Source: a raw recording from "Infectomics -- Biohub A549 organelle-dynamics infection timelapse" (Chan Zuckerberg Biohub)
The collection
Live A549 human lung adenocarcinoma cells carrying fluorescent reporters were filmed in 3D over time on Mantis, a combined label-free and light-sheet microscope, to follow organelles during infection. With this marker there are 45 dengue fields (MOI 5, five wells) and 9 uninfected control fields (well A2). Fields of one well can overlap, so they are not independent replicates.
This movie: one field of dengue-infected cells, not chosen for what it shows; it may be uneventful. Left: fluorescence, green = TOMM20 (mitochondria), magenta = pAL40 (viral infection reporter). From general knowledge, not the record, flavivirus sensors of this kind are anchored in the endoplasmic reticulum and move into the nucleus once cut by the viral protease. Right: label-free phase of the same field, one plane. 67 frames, 30 min apart, about 4 to 37 h after infection (taking the archive's 'hours post perturbation' as the first frame); 0.227 µm per pixel. Fluorescence is a projection that may not span the cells' whole depth, shown with gamma 0.7 and fixed contrast; the brightest parts can saturate. Bleaching, drift and focus are not corrected.

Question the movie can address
Do the mitochondria, the reporter signal and the cells' appearance change over the recording, and if so when and in which cells?

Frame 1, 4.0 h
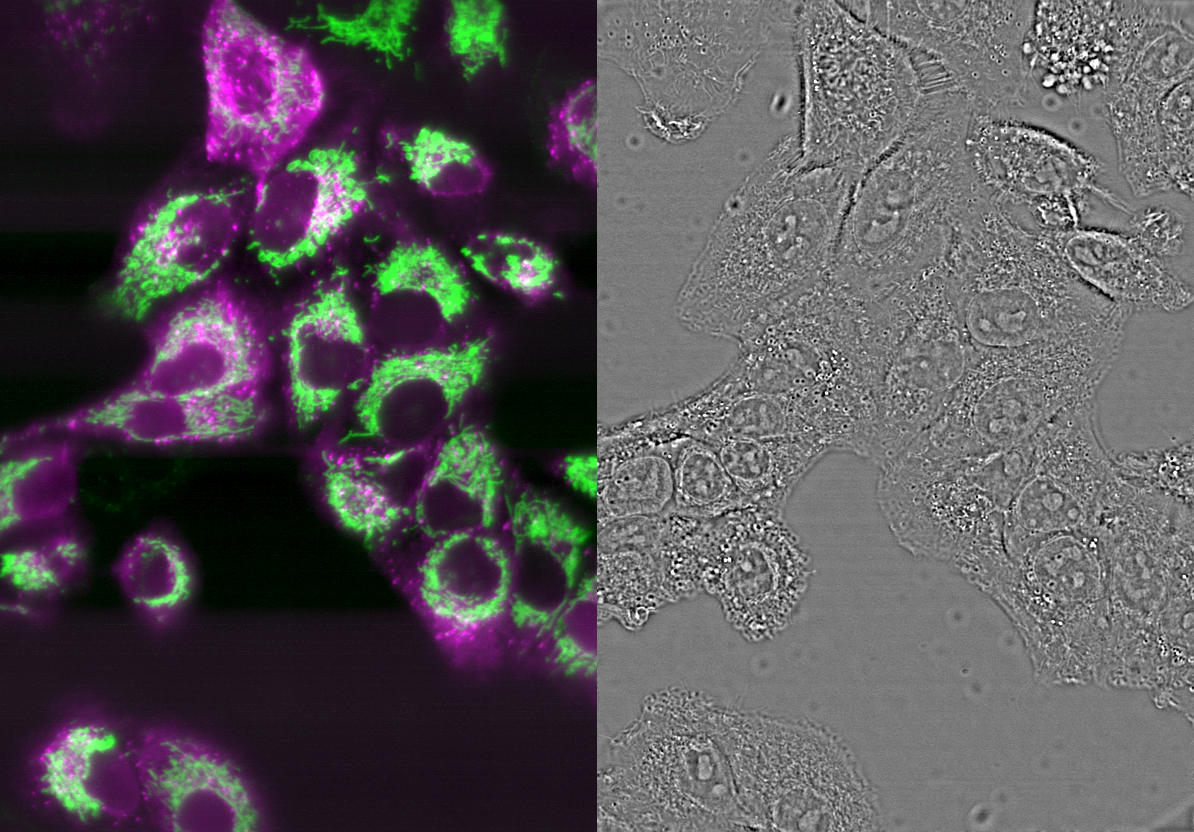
These are A549 lung epithelial cells, spread in flat, connected islands with open substrate between them. Their mitochondria import most of their proteins through the outer-membrane TOM complex, of which TOMM20 is a receptor, and the network constantly fuses, divides and moves along microtubules. Dengue virus translates its polyprotein at the endoplasmic reticulum and builds its replication sites there. Its protease should free the pAL40 reporter to enter the nucleus, if the reporter has the usual design, in which NS2B3 cuts a nuclear-targeted fluorescent protein off an ER anchor [PMC9640912]. The movie can therefore ask whether mitochondrial form changes alongside signs of infection.

At about 4 h, viral protein is probably still scarce. Most cells look healthy, with clear nuclei and nucleoli in phase and TOMM20-labelled tubules crowded around or to one side of the nucleus. The mitochondria already differ between cells: in a few upper cells they are swollen, rounded or ring-like, perhaps from stress or high TOMM20 expression, so swelling alone cannot be read as infection. Reporter level also varies widely. The brightest cell holds it mainly in the cytoplasm, but its granular phase texture without a distinct nucleus suggests it is entering mitosis, which makes it a poor baseline. Several others show faint, smooth nuclear signal, as uninfected fields also do at this time, so any later rise must be judged against it. One cell at the island's upper edge is packed with refractile vesicles, yet keeps a bright TOMM20 network, so it is probably alive.

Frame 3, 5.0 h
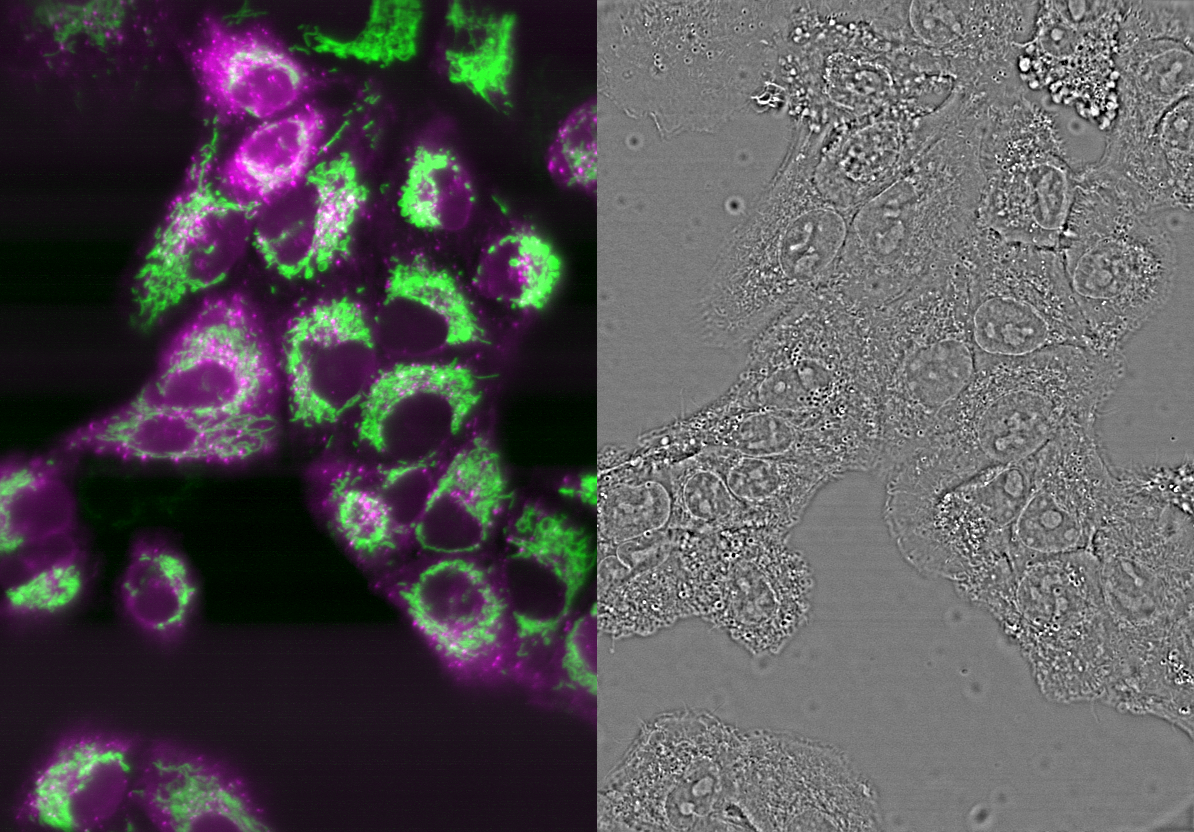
The brightest reporter cell at the island's upper end divides. At 4.0 h it was granular in phase with no distinct nucleus, so it was probably already entering mitosis. Half an hour later two small rounded daughters stand in its place, and by 5.0 h both are respreading with re-formed nuclei and TOMM20-labelled mitochondria around them. Both daughters now hold clear nuclear reporter signal, although their cytoplasm is brighter still. This need not mean protease cleavage, since envelope breakdown could let soluble reporter mix and be caught in the new nuclei. Their dimmer signal at 4.5 h probably reflects rounding out of the imaged depth.

The two narrow, bright-edged cells at the upper right also flatten; joined by a strand at 4.0 h, they may be recent sisters. Elsewhere the mitochondria shift position but stay tubular, or swollen in the same upper cells, with no general nuclear rise in reporter. Infection has not visibly stopped division here.

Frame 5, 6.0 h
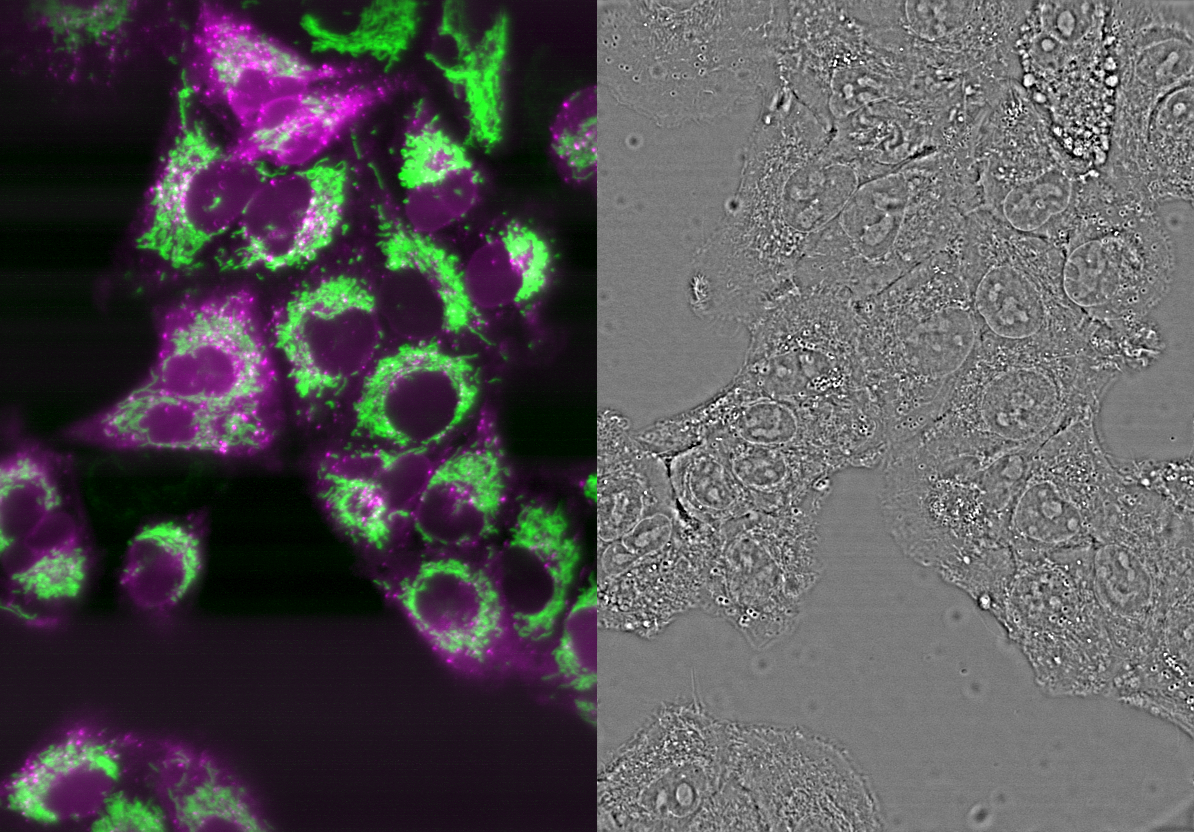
The cells are mainly moving, spreading and rearranging their mitochondria, with no clear sign of reporter cleavage. The two daughters flatten further between 5.0 and 6.0 h and come to lie against each other. Their mitochondria spread from tight perinuclear collars into the widening cytoplasm, as expected when interphase microtubules re-extend after division. Reporter remains strong in both their nuclei and cytoplasm.

In the island's centre, one cell's mitochondrial crescent closes into a near-complete ring around the nucleus, while its upper neighbour's becomes a strip along one side. Both networks stay tubular, so this looks like transport and nuclear repositioning rather than fragmentation. In two upper-right cells the nucleus becomes easier to see as mitochondria gather to one side, without convincing nuclear brightening.

The vesicle-laden cell at the upper edge extends toward the island, showing intact nuclear outlines with nucleoli and elongated mitochondria, as a living, motile cell would.

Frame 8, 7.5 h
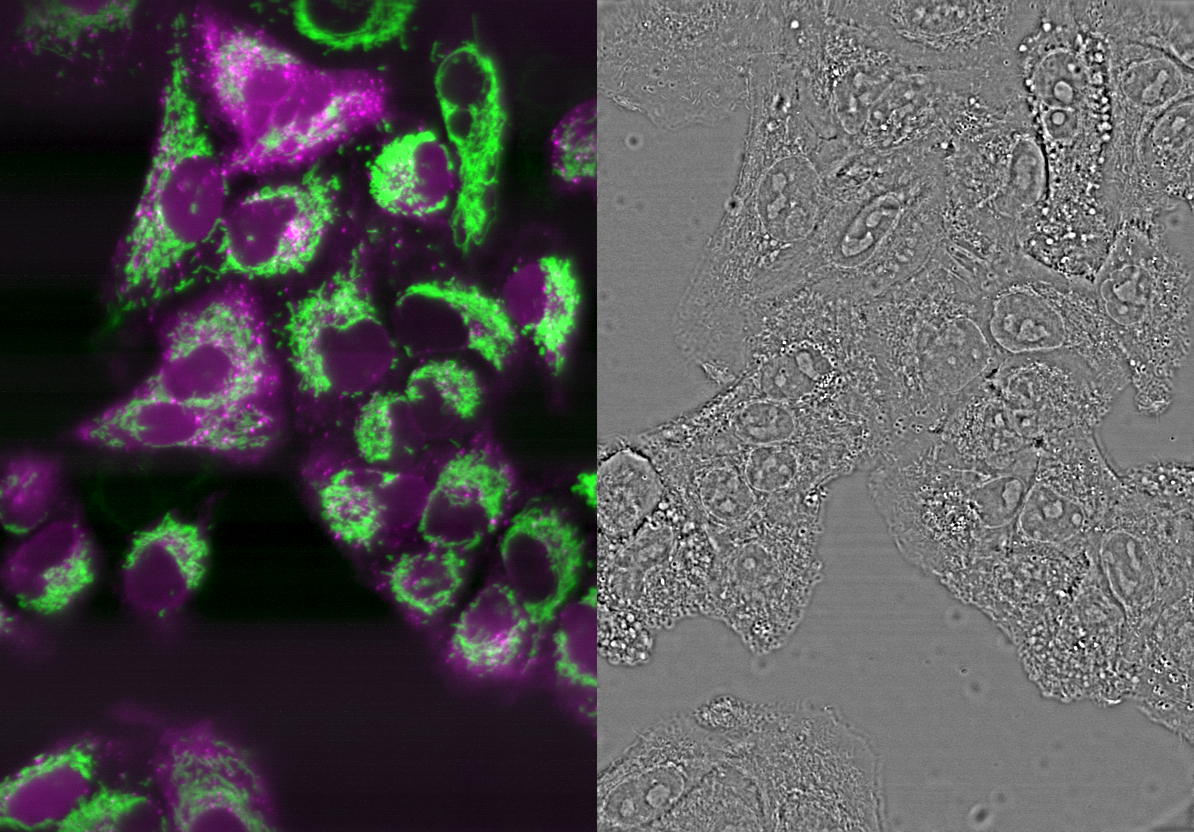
Two more cells complete division, so the cell cycle is still running at 7.5 h. One is the central cell whose mitochondria ringed the nucleus, the other a cell at the island's lower right edge. At 6.5 h both lose their clear nuclear outline, and mitochondria and reporter puncta enter the former nuclear area, as expected once the envelope breaks down. The edge cell also rounds up strongly. Each is a pair of daughters by 7.0 h, both inheriting short, tubular mitochondria. By 7.5 h the central daughters' mitochondria form opposing crescents around re-formed nuclei, so the earlier ring may have been preparation for mitosis.

These central nuclei stay faint in reporter, so division alone does not guarantee a strong nuclear signal; the first pair's brightness may reflect high expression, though cleavage remains possible.

The vesicle-laden cell crawls on into the island and is still stretched out at 7.5 h. TOMM20 now outlines two nuclei in it, a large and a smaller one, each with a nucleolus in phase, so it is probably binucleate after a failed division. Its neighbour's nucleus shifts beside it, probably pushed. No broad nuclear reporter rise or mitochondrial breakdown is evident.

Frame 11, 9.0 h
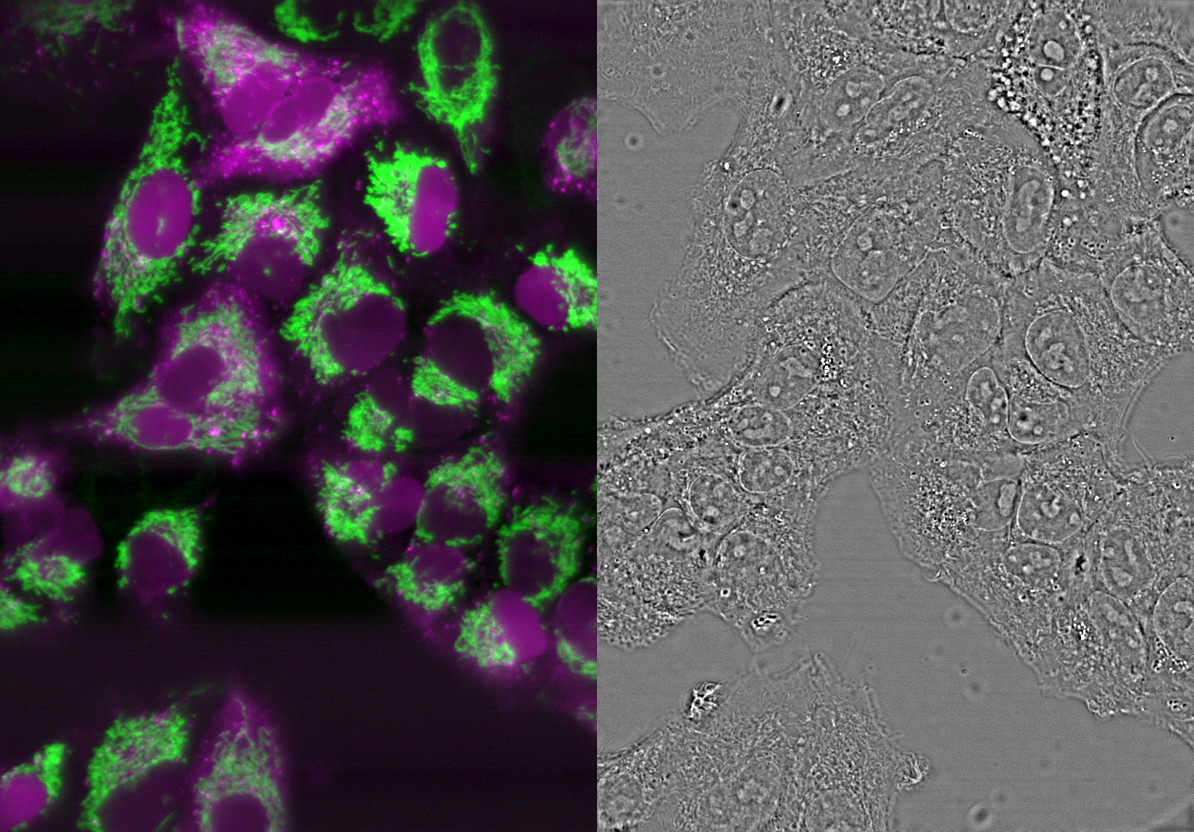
Several cells now build up reporter in their nuclei, the first change in this movie that fits viral protease activity. It rises stepwise through 9.0 h in the elongated upper-left cell, by about 70% since 7.0 h, and also in the cell with swollen, crowded mitochondria and in the right-edge cell. None of these three visibly divides in this interval, so fresh trapping after envelope breakdown is unlikely, and nuclei in uninfected fields gain no such signal. The strong nucleus at the island's lower right is different: it belongs to a daughter of the edge cell that divided at 7.0 h, so its brightening by 8.5 h could be re-import into a new nucleus. Its sister stays much dimmer, perhaps from unequal depth or release. Nuclei sliding clear of mitochondria could add to the contrast, so cleavage remains probable, not proven. The central nuclei, including the recent daughters, stay faint.

Mitochondrial collapse does not accompany this rise: the upper-left cell keeps a tubular network, while swelling in the other upper cell preceded it. The vesicle-laden cell's mitochondria close around nuclei with almost no reporter; low expression could hide infection there.

At the top edge, another cell probably divides, its mitochondrial ring giving way to two groups after rounding at 8.5 h.

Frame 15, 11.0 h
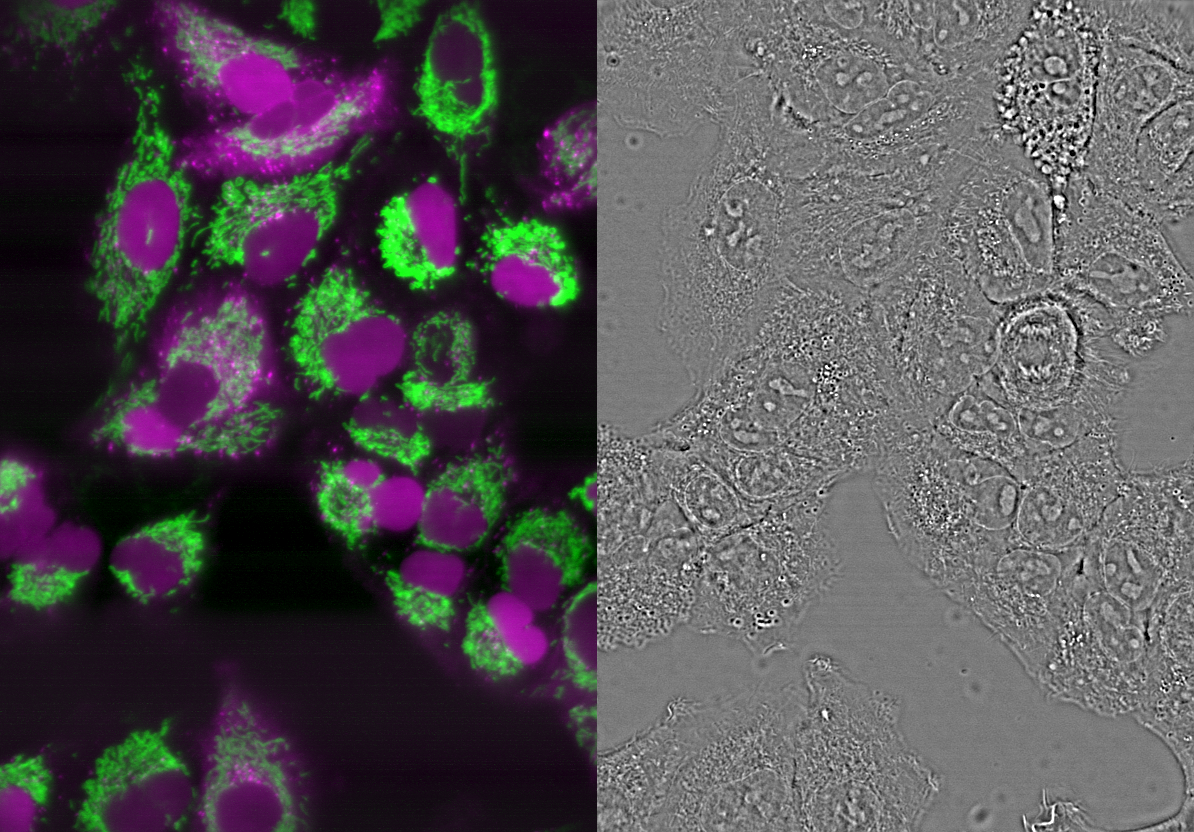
Reporter build-up now reaches cells that were faint at 9.0 h, as expected if viral protease activity is appearing in more of them. In the large cell beside the central daughters, the nucleus brightens progressively to 11.0 h. Its upper-left neighbour's nucleus also brightens, while reporter concentrated beside it at 9.0 h thins out, perhaps because it is released from membranes. Neither cell visibly divides, which argues against trapping at mitosis, although nuclear movement and depth could contribute. The central daughters' nuclei remain faint, so the rise is not uniform.

The upper-left neighbour still extends long mitochondrial tubules, with only a few rings, so reporter accumulation does not require fragmentation.

The cell above the central daughters enters mitosis. Its nuclear boundary loosens by 10.5 h; by 11.0 h it is round, with band-like chromosomes, probably in early anaphase, and mitochondria around the spindle. The vesicle-laden cell compacts, leaving a thin, mitochondria-containing tail, probably a retracting process.

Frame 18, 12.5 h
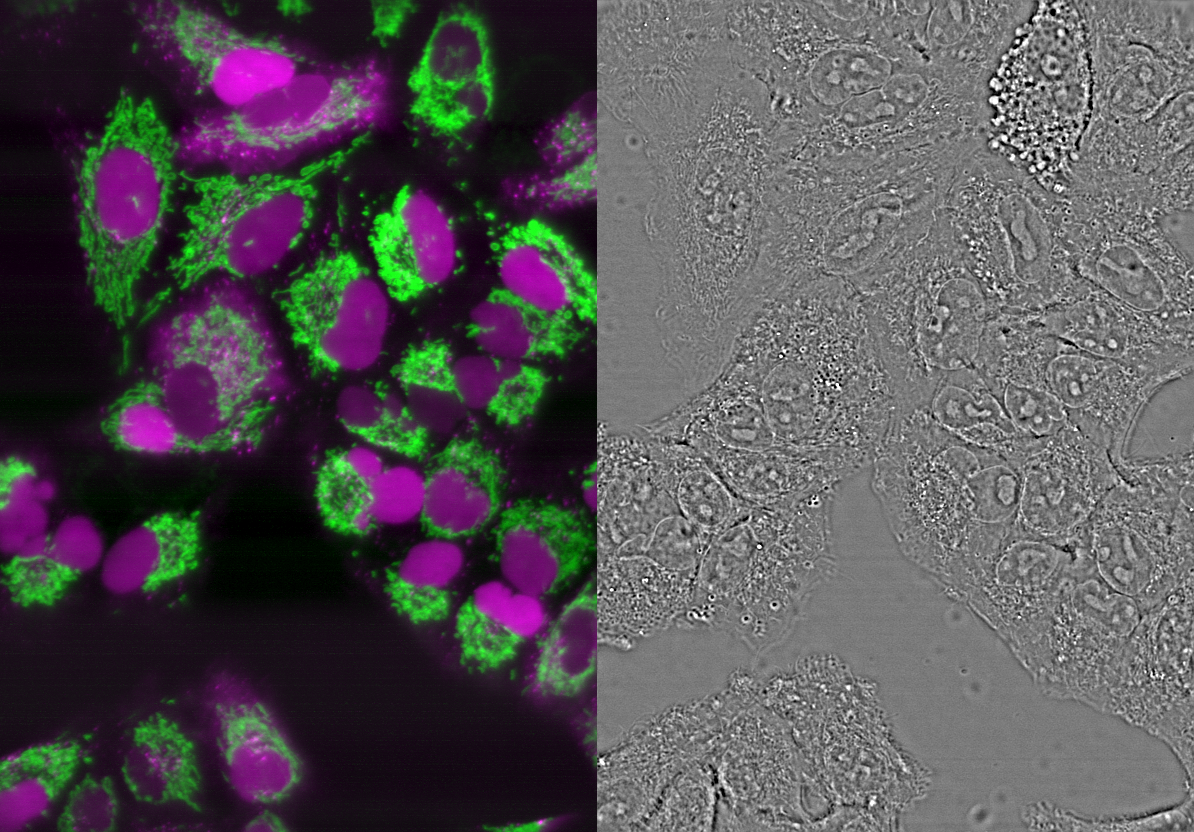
Dividing cells still complete mitosis at 12.5 h, while reporter keeps building up in some non-dividing nuclei. The anaphase cell above the central daughters has split by 11.5 h. Its daughters then respread, with nucleoli returning and mitochondria beside nuclei that hold only modest reporter, again suggesting that mitosis alone does not trap a strong signal. In the lower island, another cell rounds up at 12.0 h and becomes two smaller, respreading cells by 12.5 h. Its reporter-rich neighbour and a right-edge cell round up at 11.5 h and reflatten within 30 minutes, so they probably divided too, with sisters partly out of view.

At the left, the isolated-looking nucleus beside the lower island margin brightens steadily without visible division, fitting viral cleavage, although mitochondria moving off it also contribute. Of the two touching cells at the top, one nucleus gains reporter while the other stays dimmer.

Tubular mitochondria persist in cells with nuclear reporter. The vesicle-laden cell finishes retracting its tail but keeps a mitochondrial ring around a reporter-poor nucleus.

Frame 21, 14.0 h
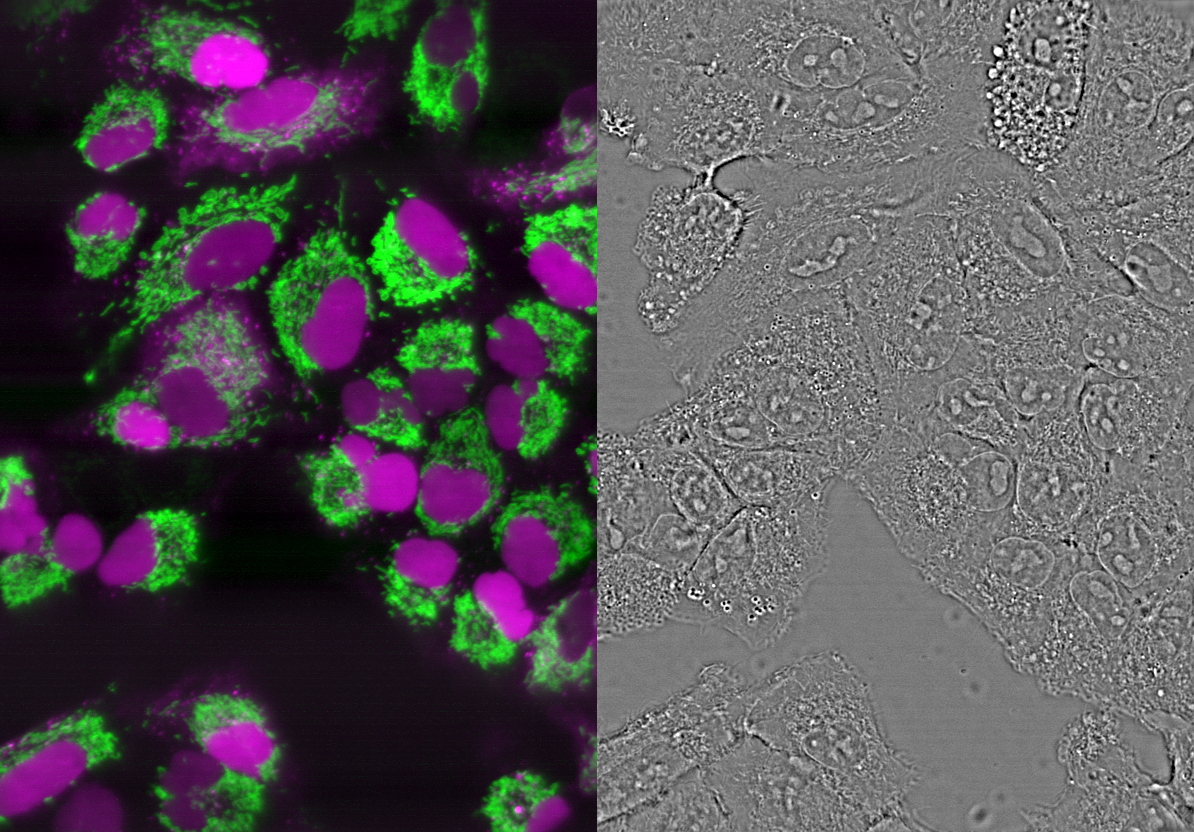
A cell that already carries nuclear reporter can still divide here. The elongated upper-left cell, whose nucleus had brightened by 9.0 h, contracts at 13.0 h. Its nuclear signal falls sharply and its mitochondria become shorter and sparser, probably through mitotic fission. Two round daughters appear at 13.5 h. By 14.0 h they are respreading, apparently still joined by a thin bridge, with reporter again concentrated in both nuclei. Loss and recovery fit soluble reporter escaping at envelope breakdown and being re-imported, although rounding out of the imaged depth also dims both markers at 13.5 h. A purely cell-cycle-linked rise is unlikely, because uninfected fields contain dividing cells and their nuclei stay dark. If the earlier rise was cleavage, infection did not block this mitosis.

In the touching pair at the top, the dimmer nucleus now gains reporter without dividing. Below, one large cell keeps reporter in its cytoplasm around a faint nucleus, so any cleavage remains uneven. Interphase mitochondria show no general collapse.

